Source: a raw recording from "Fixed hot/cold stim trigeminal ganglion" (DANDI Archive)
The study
Two-photon calcium imaging of larval zebrafish while flowing water is warmed and cooled in a fixed sequence. The target is the trigeminal ganglion, which holds the head's somatosensory neurons; the study description also names the lateral hypothalamus.

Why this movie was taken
It is one of several planes (index 2) from fish 80, 5 days old, nac -/-; Elavl3-H2B:GCaMP6s, each with its own run; not chosen for its content. Nuclear GCaMP6s in neurons brightens as calcium rises. 'vglut' in the file name may mean a second label. Single grey panel, 0.434 µm per pixel (about 167 µm wide), unlabelled; neighbouring brain and ganglia may be in view. 198 frames, 0-1073 s, each averaging 13 raw frames (5.4 s), so brief events are blurred; lightly smoothed, fixed contrast, no motion or bleaching correction. Sideways or depth shifts can mimic activity. Water: 24.8 °C at 0 s, 19.0 at 79 s, 25.2 at 118 s, 30.5 at 172 s, 28.8 at 195 s, 33.6 at 229 s, 31.8 at 321 s, 18.6 at 414 s, 18.0 at 497 s, 24.9 at 549 s, 25.6 at 629 s, 31.7 at 661 s, 32.2 at 736 s, 25.5 at 811 s, 24.6 at 865 s, 18.6 at 920 s, 18.0 at 969 s, 28.2 at 1008-1026 s, 25.5 at 1052 s, 31.8 at 1073 s.

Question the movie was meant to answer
Does nuclear calcium in these neurons change with water temperature, and if so in which cells and when?

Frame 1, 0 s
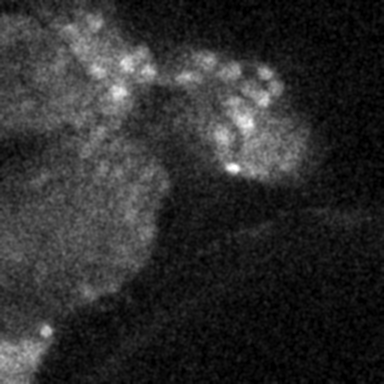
The trigeminal ganglion is a cluster of sensory neurons beside the hindbrain. Its cells send one branch into the skin of the head and another into the brain, relaying touch, irritants and temperature. Here the compact group of bright, rounded nuclei lying outside the larger neural mass is probably that ganglion, although its main lobe and its upper row could belong to different sensory ganglia. A row of nuclei bridges it to a second bright cluster along the brain's edge, which may be more ganglion or a neighbouring one; anatomy alone cannot settle this.

In other work, warming or cooling opens temperature-gated channels in skin endings, such as TRPA1 and other TRP channels; the resulting spikes admit calcium through voltage-gated channels, and some of it reaches the nucleus. H2B-anchored GCaMP6s reports that rise cell by cell and then decays over about 3.5-4.1 s in larval zebrafish (PMC8154985). Sustained firing should therefore appear as a smoothed swell, while a brief burst could fill only one or two of these 5.4 s frames. The water sequence will test which neurons follow heat, cold or the change itself.

At 24.8 °C the fish is at the starting baseline, before the first cooling. Ganglion nuclei already differ in brightness, with one small, intense spot at the ganglion's edge, while most brain tissue is dim and diffuse. Unequal reporter expression, focal depth or resting calcium could each explain this, so only later changes within a cell can indicate activity.

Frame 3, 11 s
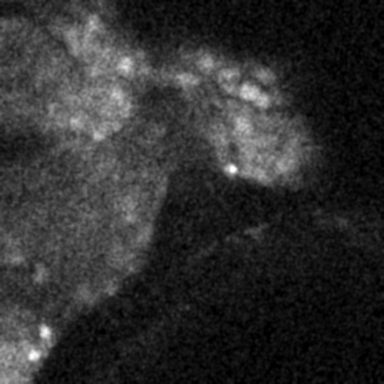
The fish has probably moved slightly in depth, bringing a different layer of neurons into focus, so this interval does not yet show a temperature response. Several ganglion nuclei, including those in its middle and at its outer rim, fade step by step over 11 s, while two adjacent nuclei near the rim become more prominent. At the same time, the nearby brain-edge cluster loses distinct nuclei and takes on a rounder border, and a second intense spot appears in the far cluster beyond the large neural mass. Calcium can change a nucleus's brightness but cannot redraw a tissue's outline, so different cells entering the plane explain the whole pattern better than coordinated firing.

The rim pair could still include a real calcium rise from spontaneous activity or early cooling, but the shift hides it. The intense spot at the ganglion's edge persists, offering a landmark for following the same cells once the plane settles.

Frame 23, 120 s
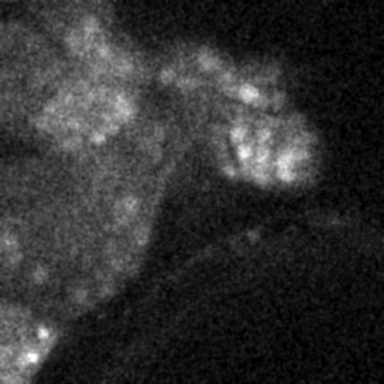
Cooling has probably activated neurons in the ganglion's upper row, the first thermal response here. The nucleus at the row's brain-facing end roughly doubles its signal between about 30 and 80 s, as the water falls from 24 to 19 °C, and is back near its starting level by 103 s, after rewarming begins. Weaker rises appear in the row's middle and rim nuclei and in the bridging row. Most of the brain-facing cell's rise comes before 70 s, while the brain's own pattern is steady; after that the plane shifts somewhat, so the peak may be partly focus. The fall would fit calcium clearing once cooling stops.

A different event begins at 120 s, with the water back near 25 °C. Several nuclei in the middle and outer part of the main lobe brighten together, by about half on average, within one frame, while the upper row does not. The brain's pattern hardly changes, so synchronous firing is more likely than a new layer. Neighbouring planes of the same fish support this: there too these nuclei are dim except in brief flashes, so no permanently bright layer lies just above or below.

What fired them is open. Rewarming, rebound after cold, touch or the fish's own movement could each do it, and movement was not recorded.

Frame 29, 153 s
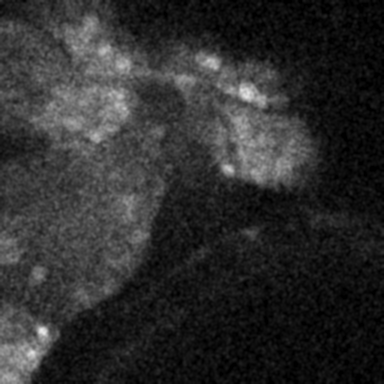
A group of main-lobe neurons has just fired a brief, synchronous burst. Their nuclear signal about doubles at 125 s, drops to a fifth of that rise or less by 131 s, and then stays near baseline through 153 s. Published decay for H2B-GCaMP6s, about 4 s, would remove roughly three quarters of the signal within one 5.4 s frame, so calcium clearance accounts for most of this fall. The brain's pattern stays nearly the same, as expected if the cells changed and the plane did not. Firing together points to a shared drive, such as a struggle or a disturbance of the water exciting touch- or flow-sensitive endings, but nothing here records movement. The lobe could even include a lateral-line ganglion, which serves the flow sense.

At least one upper-row neuron probably joins in. A nucleus at the brain-facing end stands out at 125 s and fades over the next several frames, with a smaller, fainter neighbour fading too. Because it starts with the lobe's burst, it is better linked to that event than to rewarming.

No main-lobe nucleus clearly rises again by 153 s, although the water is by then near 28 °C, so this warming alone does not visibly recruit them.

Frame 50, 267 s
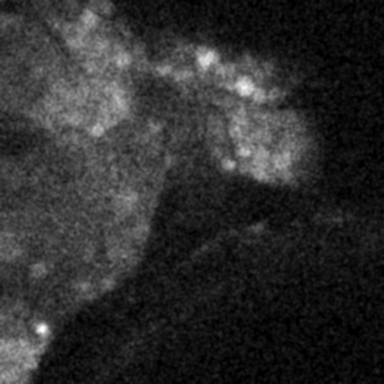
The neuron at the brain-facing end of the upper row becomes active in hot water, although it also brightened during the first cooling. Its nucleus is dim at 229 s, when the water peaks at 33.6 °C, is about 50% above its low level by 251 s and doubled by 267 s. The water slips to 32.3 °C over the same time. The cell could therefore be responding to strong heat, or again to a fall in temperature, this time a small one; its history favours the fall. Its brightest neighbour stays nearly steady, so only part of the row changes. A rise over tens of seconds fits nuclear GCaMP6s following sustained firing, although slight drift cannot be excluded, and the nucleus had flickered by 10-20% in the preceding frames.

The main lobe fires another synchronous burst at 202 s, about half as strong as the one at 125 s and gone in the next frame, while the brain's pattern stays much the same. It falls in the middle of a warming ramp, whereas the 125 s burst came in nearly steady water, which weakens any link to temperature. Between bursts the lobe shows no broad rise even at 33.6 °C, arguing against heat exciting all its neurons alike.

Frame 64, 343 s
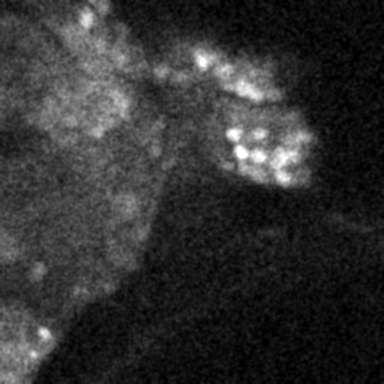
About eight main-lobe neurons fire together again at 343 s, their nuclear signal nearly doubling within one frame. They are the cells that burst at 125 s, in the same arrangement. A small tissue shift comes with it, for the edge landmark fades and the far cluster gains a second spot, but the lobe was even and dim through the earlier changes of plane. A struggle could link the two, moving the tissue and exciting touch- or flow-sensitive neurons. Sustained 32 °C water recruits none of these cells visibly before about 320 s, when the lobe flickers weakly.

The upper row does something separate as the water starts to cool. From 316 to 327 s its brain-facing nucleus rises from about 0.6 to 1.6 times above its low level, and its middle neighbour, until then nearly flat, doubles. Cooling is due to begin at 321 s, from 31.8 °C, so both cells respond while the water is still hot and so are probably sensing the fall rather than absolute cold.

The match is not exclusive. On the hot plateau the brain-facing nucleus had already swung up by 294 s and down by 310 s, and a cell just inside the rim brightened around 294-310 s. Some firing therefore occurs in nearly steady heat.

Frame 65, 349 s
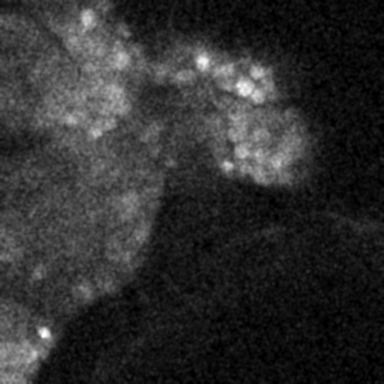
The main-lobe burst is dying away as calcium clearance would predict. Within one frame its neurons lose most of their added signal, four fifths or more in most of them, and two or three keep a faint glow where the bright nuclei lay, probably calcium not yet cleared. With a decay near 4 s, loss on this scale between successive 5.4 s averages is expected. The burst at 125 s fell in much the same way during nearly steady water, and this one comes early in cooling, so the cells share a drive that does not follow temperature in any simple way.

The plane is also moving: the edge landmark returns, the far cluster's second spot fades and the upper row's elongated streak resolves into separate round nuclei. That motion does not explain the lobe's flash, but it does cloud the row. The nucleus at its outer rim climbs from near baseline at 338 s to about double by 349 s, with the water near 28.5 °C, which could be a neuron recruited as cooling proceeds. Because it becomes sharper in the same frames, part of that rise may be focus.

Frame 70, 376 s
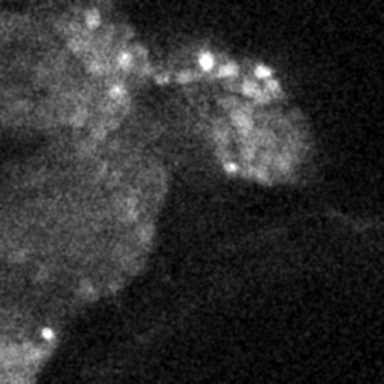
Falling temperature is now probably driving several upper-row neurons. The brain-facing nucleus brightens from 349 to 376 s, as the water drops from about 28 to 24 °C, and the nucleus at the row's outer rim rises even more, from about double its low level to more than triple. The middle neighbour and a bridging-row nucleus also climb, the latter only from about 360 s. Progressive rises without the one-frame jump and fall of the main-lobe bursts are what sustained firing should produce in nuclear GCaMP6s. The staggered order, with brain-facing and middle cells first, rim next and bridging row last, could mean that the neurons have different cold thresholds. Their formerly brightest neighbour stays level or dims slightly, so the response is cell-specific.

Drift is real too: the brain's edge bulges farther toward the ganglion, and nuclei sharpen at the brain-edge cluster. Opposite changes in neighbouring row cells would also fit a changing plane. Planes above and below in the same fish, however, show upper-row nuclei brightening in the same part of the temperature sequence, so drift alone is unlikely to explain it. The main lobe's leftover glow is mostly gone by 354 s, and the lobe shows no broad cold response.

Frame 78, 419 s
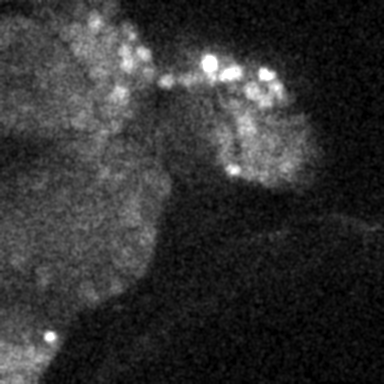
Several upper-row neurons hold or increase their nuclear calcium signal as the water falls to 18.6 °C, which strengthens the case for cold-driven firing in this part of the ganglion. The nucleus at the brain-facing end is now at the top of the display range, so its slightly larger look may only reflect that limit. The rim nucleus stays bright. Their neighbour between them brightens clearly by 392 s, to about three times its low level. The bridging-row nucleus also rises by 381 s and stays up, so it seems to need colder water than the first cells did. Such sustained signals would fit cells that report continuing or deepening cold, rather than only the start of cooling.

The response may reach farther than the row. An elongated nucleus at the main lobe's inner margin brightens modestly, and several nuclei in the brain-edge cluster become intense by 419 s. Nuclei in that cluster brighten with cooling in neighbouring planes of this fish too.

The plane is still drifting, however, so some brightening, above all in the brain-edge cluster, may be better focus. The rest of the main lobe stays even, again arguing against ganglion-wide cold excitation. A fall in these cells during rewarming would be informative.

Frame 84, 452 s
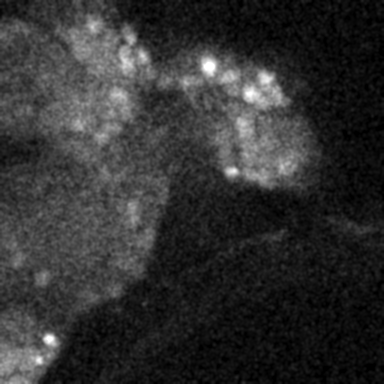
The upper-row neurons lose nuclear calcium signal while the water is still near 18 °C, as expected if falling temperature drove them and their firing adapted once the cold became steady. The bridging-row cold candidate fades from 425 s and is barely distinct by 447 s. The rim nucleus and the middle neighbour also weaken, the latter less smoothly, dipping at 430 s and partly recovering at 436 s. The nucleus at the brain-facing end shrinks and dims but remains the row's brightest. This weakens my suggestion at 419 s that these cells report continuing cold.

Declines over tens of seconds are plausible for nuclear GCaMP6s, but drift could contribute: the brain's edge pulls back, the far cluster's second spot reappears and the edge landmark dims slightly. One nucleus just inside the rim instead brightens by 452 s, either a different response or a cell coming into focus. The main lobe remains even, again showing no broad cold response.

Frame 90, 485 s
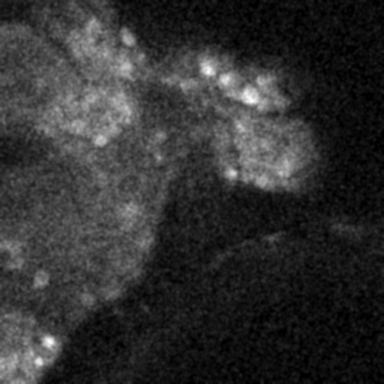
Steady cold near 18 °C leaves the upper-row neurons diverging. The nucleus at the brain-facing end dims gradually through 485 s, and the rim nucleus falls to a weak glow by about 468 s, extending the decline I attributed to adaptation. The nucleus just inside the rim instead brightens by 463 s and stays the row's brightest, while the middle neighbour becomes a distinct round spot from 468 s. Some cells could respond late or keep firing in the cold, but with no new temperature change a shared thermal signal does not explain this split.

Slow depth drift probably explains much of it. The edge landmark weakens, the brain-edge cluster regains its rounded border, and small nuclei along the adjacent brain margin appear at 474 s and largely vanish by 479 s, too fast for nuclear calcium clearance. Adaptation at 452 s is therefore less secure. The bridging-row candidate stays faint, and the main lobe still shows no broad cold response.

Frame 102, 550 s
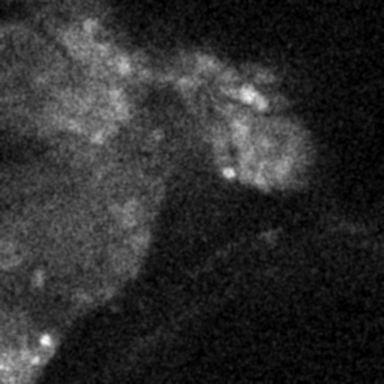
Two upper-row neurons lose nuclear signal across the end of the cold and the rewarming to 25 °C, but warming probably did not start the loss. The brain-facing nucleus and its middle neighbour are already dimmer at 496 s, with the water still near 18 °C, and both are weak and indistinct by 528 s. Fading cold-driven firing could produce the early decline. The brain-facing cell loses the last of its added signal between about 500 and 522 s, during the ramp, so rewarming could have finished the decline by closing cold-sensitive channels. Yet a nucleus on the nearby brain margin fades too, the brain-edge cluster loses its rounded border, and the edge landmark sharpens by 550 s, so a depth change probably contributes. The fall is therefore not the clean rewarming test I hoped for at 419 s.

The nucleus inside the rim stays bright through cold and warming, which suggests strong expression or high resting calcium rather than cold firing; a neighbour beside it becomes distinct at 550 s. The main lobe shows no group of activated nuclei, so a burst like the one during the first return to 25 °C does not accompany this warming ramp.

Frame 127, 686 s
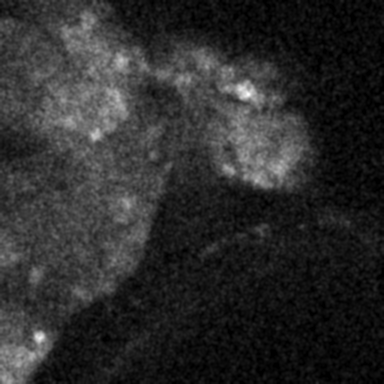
The main-lobe neurons fire another synchronous burst at 583-588 s, with the water steady near 25 °C. The same arrangement of nuclei brightens by about 70% on average in both frames and is back near baseline by 594 s, while the brain's pattern does not change. This is the clearest sign so far that temperature does not trigger them. A struggle, touch or disturbance of the flow remains possible, but none is recorded. The cell beside the bright nucleus inside the rim brightens briefly with them.

The trigeminal neurons show no clear heat response, although the water warms from about 25 °C at 629 s to nearly 32 °C by 661 s. Apart from the burst and a weak flicker near 675 s, the main lobe stays even, and no upper-row nucleus shows a sustained rise after the warming. The brain-facing nucleus instead goes the other way: it creeps up slightly in steady 25 °C water, to about 40% above its low level by 632 s, and sinks back by 643 s as warming starts, as expected of a cold-driven cell. Its activity near 32 °C, seen at 267 s after a hotter peak, has not returned by 686 s. The brightest nucleus inside the rim stays bright at 25 °C and through the warming, which suggests strong expression or high resting calcium.

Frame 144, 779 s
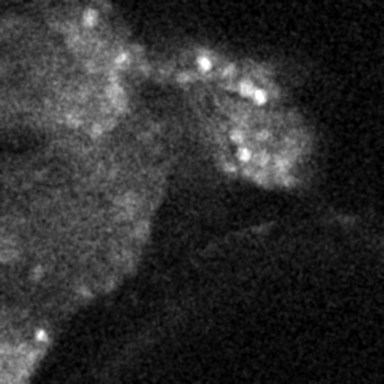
Falling temperature is probably activating the brain-facing upper-row neuron again. Its nucleus is strongly bright by 779 s, about 1.6 times above its low level, while the water drops from 32.2 °C at 736 s to 28.8 °C. The middle neighbour follows more weakly. The same cells brightened early in the cooling from 321 s, and because the water is again still warm, they would be sensing the fall itself rather than absolute cold.

The timing is imperfect. The brain-facing nucleus first swells at 735-741 s, around or just before cooling begins, sinks by 752 s and only then climbs steadily. The rim-side cell of the bright pair is already rising from 724 s in steady 32 °C water. Some activity therefore precedes the temperature fall, as it did on the earlier hot plateau. Slow depth drift also continues, since a brain-edge nucleus fades while one farther along the brain sharpens.

In the main lobe a few nuclei, two of them prominent, brighten together at 773-779 s, more weakly than in the previous burst. They occupy the same positions as before, and no abrupt change in the brain goes with them, so another burst is more likely than a new layer. Like the one at 343 s it falls early in cooling, but others have come in steady water.

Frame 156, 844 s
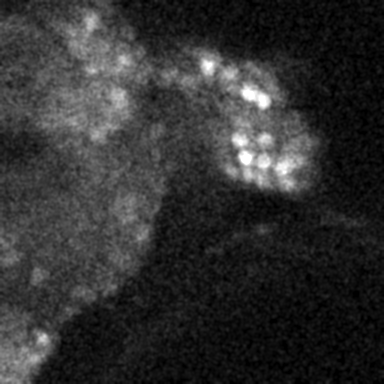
Two upper-row neurons now give stronger evidence of being driven by falling temperature. The brain-facing nucleus stays intense through 801 s, then dims modestly from 812 s, about when the fall slows near 25 °C. Its middle neighbour reaches its peak at about 795-806 s, near double its low level, then weakens by 822-833 s. This rise and fall fits calcium following a cooling response that partly adapts, with the brain-facing cell the more sustained of the two, although subtle drift remains possible. The bridging-row nucleus, which responded in the cooling toward 19 °C, hardly brightens here, so it may need colder water than 25 °C.

The main-lobe neurons behave differently. The few bright ones at 779 s are back at baseline by 784 s, and about eight brighten abruptly at 844 s, their signal doubling within one frame, with the earlier pair in the same places. The water is near 25 °C and almost steady. The edge landmark changes little and the brain's pattern does not jump, so the cells are again firing together rather than entering the plane. The early-cooling burst at 779 s was thus probably not a response to cooling. A shared mechanical or movement-related input remains the most likely cause, but it is not visible here.

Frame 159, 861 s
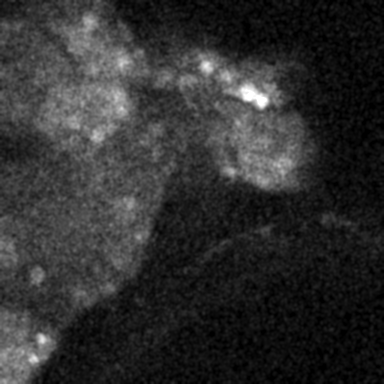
The main-lobe burst lasts two frames and ends abruptly. About eight nuclei remain at twice their baseline at 850 s and nearly all are level with the lobe by 855 s, with the water steady near 25 °C. The fall is somewhat faster than a 4 s decay from the end of the frame would give, so firing probably stopped earlier within the 850 s average. The brain-edge cluster slowly regains its rounded border, but no abrupt change of plane matches the flash. Strong bursts have now come during slight temperature changes, early cooling and steady 25 °C, so temperature is unlikely to be their trigger; struggling could still excite touch- or flow-sensitive cells.

Part of the upper row takes part. At 850 s a bright partner appears beside the brain-facing nucleus, and the pair inside the rim becomes so bright that it reaches the display limit. The pair then stays high through 861 s, decaying more slowly than the lobe, which suggests longer firing in these cells. The brain-facing nucleus dims by 861 s from its cooling level, probably helped by a slow drift of the plane, so its decline cannot be credited to calcium alone. The far cluster's second spot strengthens as the group leaves, the reverse of 343-349 s, so it is not a consistent marker of depth.

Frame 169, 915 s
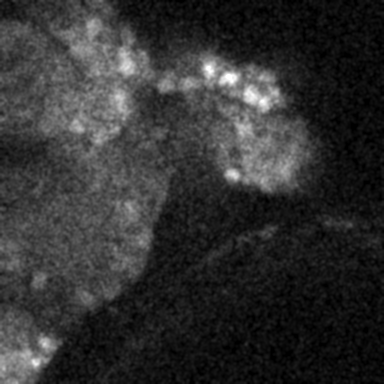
Falling temperature is probably driving the upper-row neurons once more, as in each earlier large cooling. The brain-facing nucleus dims through 877 s and recovers from 882 s, while the middle neighbour rises over the same frames and goes higher, to nearly three times its low level by 915 s. The water drops from 24.6 °C at 865 s toward 18.6 °C at 920 s, so these rises fall within the ramp. Neither cell clearly leads here, so their order does not give a reliable threshold. The bridging-row nuclei become distinct by 899-904 s and rim nuclei by 904-915 s, in water near 20 °C. Both groups also brightened strongly in the cooling toward 18.6 °C but only weakly in the one that stopped near 25 °C, which suggests that they need deeper cold than the brain-facing cell.

Focus still confounds the size of the response: the brain-edge cluster loses its rounded border. The edge landmark brightens too, but it has done so in each deep cooling, so it may itself be a cold-responsive cell rather than a neutral depth marker. The bright pair inside the rim changes little from its level after the burst, so the brightening is not uniform. The main lobe shows only one vague new spot, so any cold drive remains restricted to part of the cells.

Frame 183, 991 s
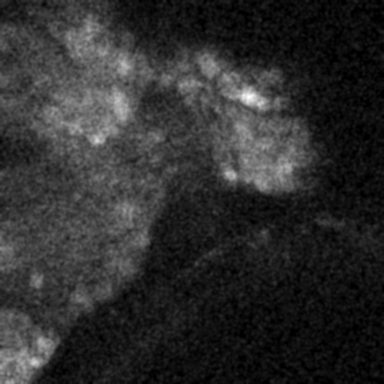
The upper-row neurons lose their nuclear calcium signal during steady cold, as expected if they respond mainly to falling temperature and then adapt. The middle neighbour peaks around 926 s, at about three times its low level just after the water reaches 18.6 °C, and has lost half of that rise by 947 s. The brain's pattern changes little until about 948 s, so this early loss is better evidence of calcium clearing than the later ones. The brain-facing nucleus stays bright a little longer, dims from about 947 s and is only a weak glow by 991 s. It also held its signal longer than the middle cell in the previous deep cold, so the two may adapt at different rates.

The later fading has mixed causes. The brain-edge cluster regains its rounded border and far-cluster and brain-margin nuclei weaken, suggesting a depth drift after about 950 s. Rewarming begins at about 969 s and reaches 23 °C by 991 s; it cannot have started declines already under way, but the final drop of both cells between 980 and 991 s fits cold drive being removed. Of the pair inside the rim, the inner cell stays bright, consistent with high expression or resting calcium, while the rim-side cell dims with the warming. The main lobe recruits no clear group.

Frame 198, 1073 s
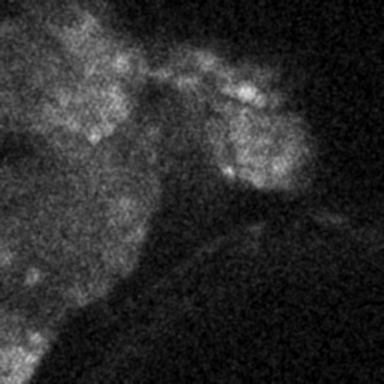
The upper-row neurons show no clear response to this rewarming, although the water rises from about 18 °C to 28 °C by 1008 s. The brain-facing and middle nuclei remain at their low level. That fits cells whose cold-driven calcium has already decayed, with no sign that warming re-excites them.

The main lobe does act. At 1024-1029 s its familiar group of nuclei brightens together by about 45%, a weaker burst than at 844 s, and is gone by 1035 s. The water is nearly steady near 28 °C, just before it begins to dip, and the brain's pattern does not jump, so this is again better explained by a brief shared input than by temperature or a change of plane.

The brief dip to 25.5 °C at 1052 s offers a small cooling test. The middle nucleus is about 25% brighter at 1046-1057 s and the brain-facing one slightly so, both fading by 1073 s, but this is no larger than earlier flicker. The drop may be too small or too short to drive a visible nuclear signal.

The last frame coincides with 31.8 °C, too early to exclude a slow heat response. Overall, falling temperature remains the best-supported trigger in the upper row, while depth drift limits how far response sizes can be trusted.

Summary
Trigeminal neurons sense temperature and touch in the head skin and relay them to the brain. In other work, temperature-gated channels trigger spikes, and the calcium that follows brightens nuclear GCaMP6s, which then decays over about 4 s (PMC8154985). Two behaviours stand out here. A set of upper-row neurons probably responds to falling temperature. The brain-facing nucleus doubled in the first cooling (about 30-80 s) and rose again from 316-327, 752-779 and 877-926 s. Its middle neighbour rose with it, most strongly by 392 and 926 s. Rim and bridging-row nuclei joined mainly when the water fell well below 25 °C. All faded during steady cold, which suggests adaptation, and were near baseline after rewarming.

Most main-lobe neurons ignored temperature but fired brief synchronous bursts at 120-125, 202, 343, 583-588, 773-779, 844-850 and 1024-1029 s. The same arrangement of about eight nuclei took part in the strong ones, and they faded within a frame or two, as calcium clearance allows. One nucleus inside the rim stayed bright regardless of temperature, probably through strong expression or high resting calcium; its rim-side partner varied.

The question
The movie answers it partly. Nuclear calcium probably rises during cooling in a minority of cells. Depth drift partly follows the coolings, but it does not explain them. When the brain's pattern shows a similar plane, the brain-facing nucleus is about 1.2-1.7 times above its low level in cooling and within 10% of it on average in warm water. Planes above and below in the same fish show upper-row nuclei brightening with the same coolings, and one other fish has ganglion nuclei that do so too. Several brain-edge nuclei also brighten in the cold, and the ganglion's edge landmark does as well, so that spot is a poor depth marker.

No cell clearly follows warming. The brain-facing neuron was active near 32 °C at 251-310 s, but only after the water had slipped from its 33.6 °C peak; it stayed near its low level through most of the next hot plateau, until about 714 s. Some activity on hot plateaus without a temperature fall remains unexplained, and the 1052 s dip evoked little. Drift and the display limit prevent exact response sizes, latencies and cell counts.

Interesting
1. The main-lobe bursts recur at steady 25 °C, in warming and in cooling. Between bursts these nuclei are equally dim at every depth the plane visits, and neighbouring planes show the same cells flashing, so I am confident that they fire together rather than drift into view. The trigger is a guess: struggling, touch or a flow disturbance. The lobe may even be a lateral-line ganglion. Tail tracking, a flow record and ganglion-specific labels would test this.

2. The bridging-row and rim cells brightened strongly only in coolings that ended near 19 °C, while the brain-facing and middle cells also responded in water above 28 °C. This could mean graded cold thresholds, with the first cells sensing the fall itself (moderate confidence). The order of the brain-facing and middle cells was not consistent. Ramps of different depth and speed, held in focus, would test it.

3. Cold candidates lie in the upper row, the bridging row, the lobe's inner margin and the brain-edge cluster, not in the bursting group. They could be a grouped subtype, or the two groups could belong to different ganglia (low confidence). Whole-ganglion imaging, local skin cooling and channel-gene staining would test it.

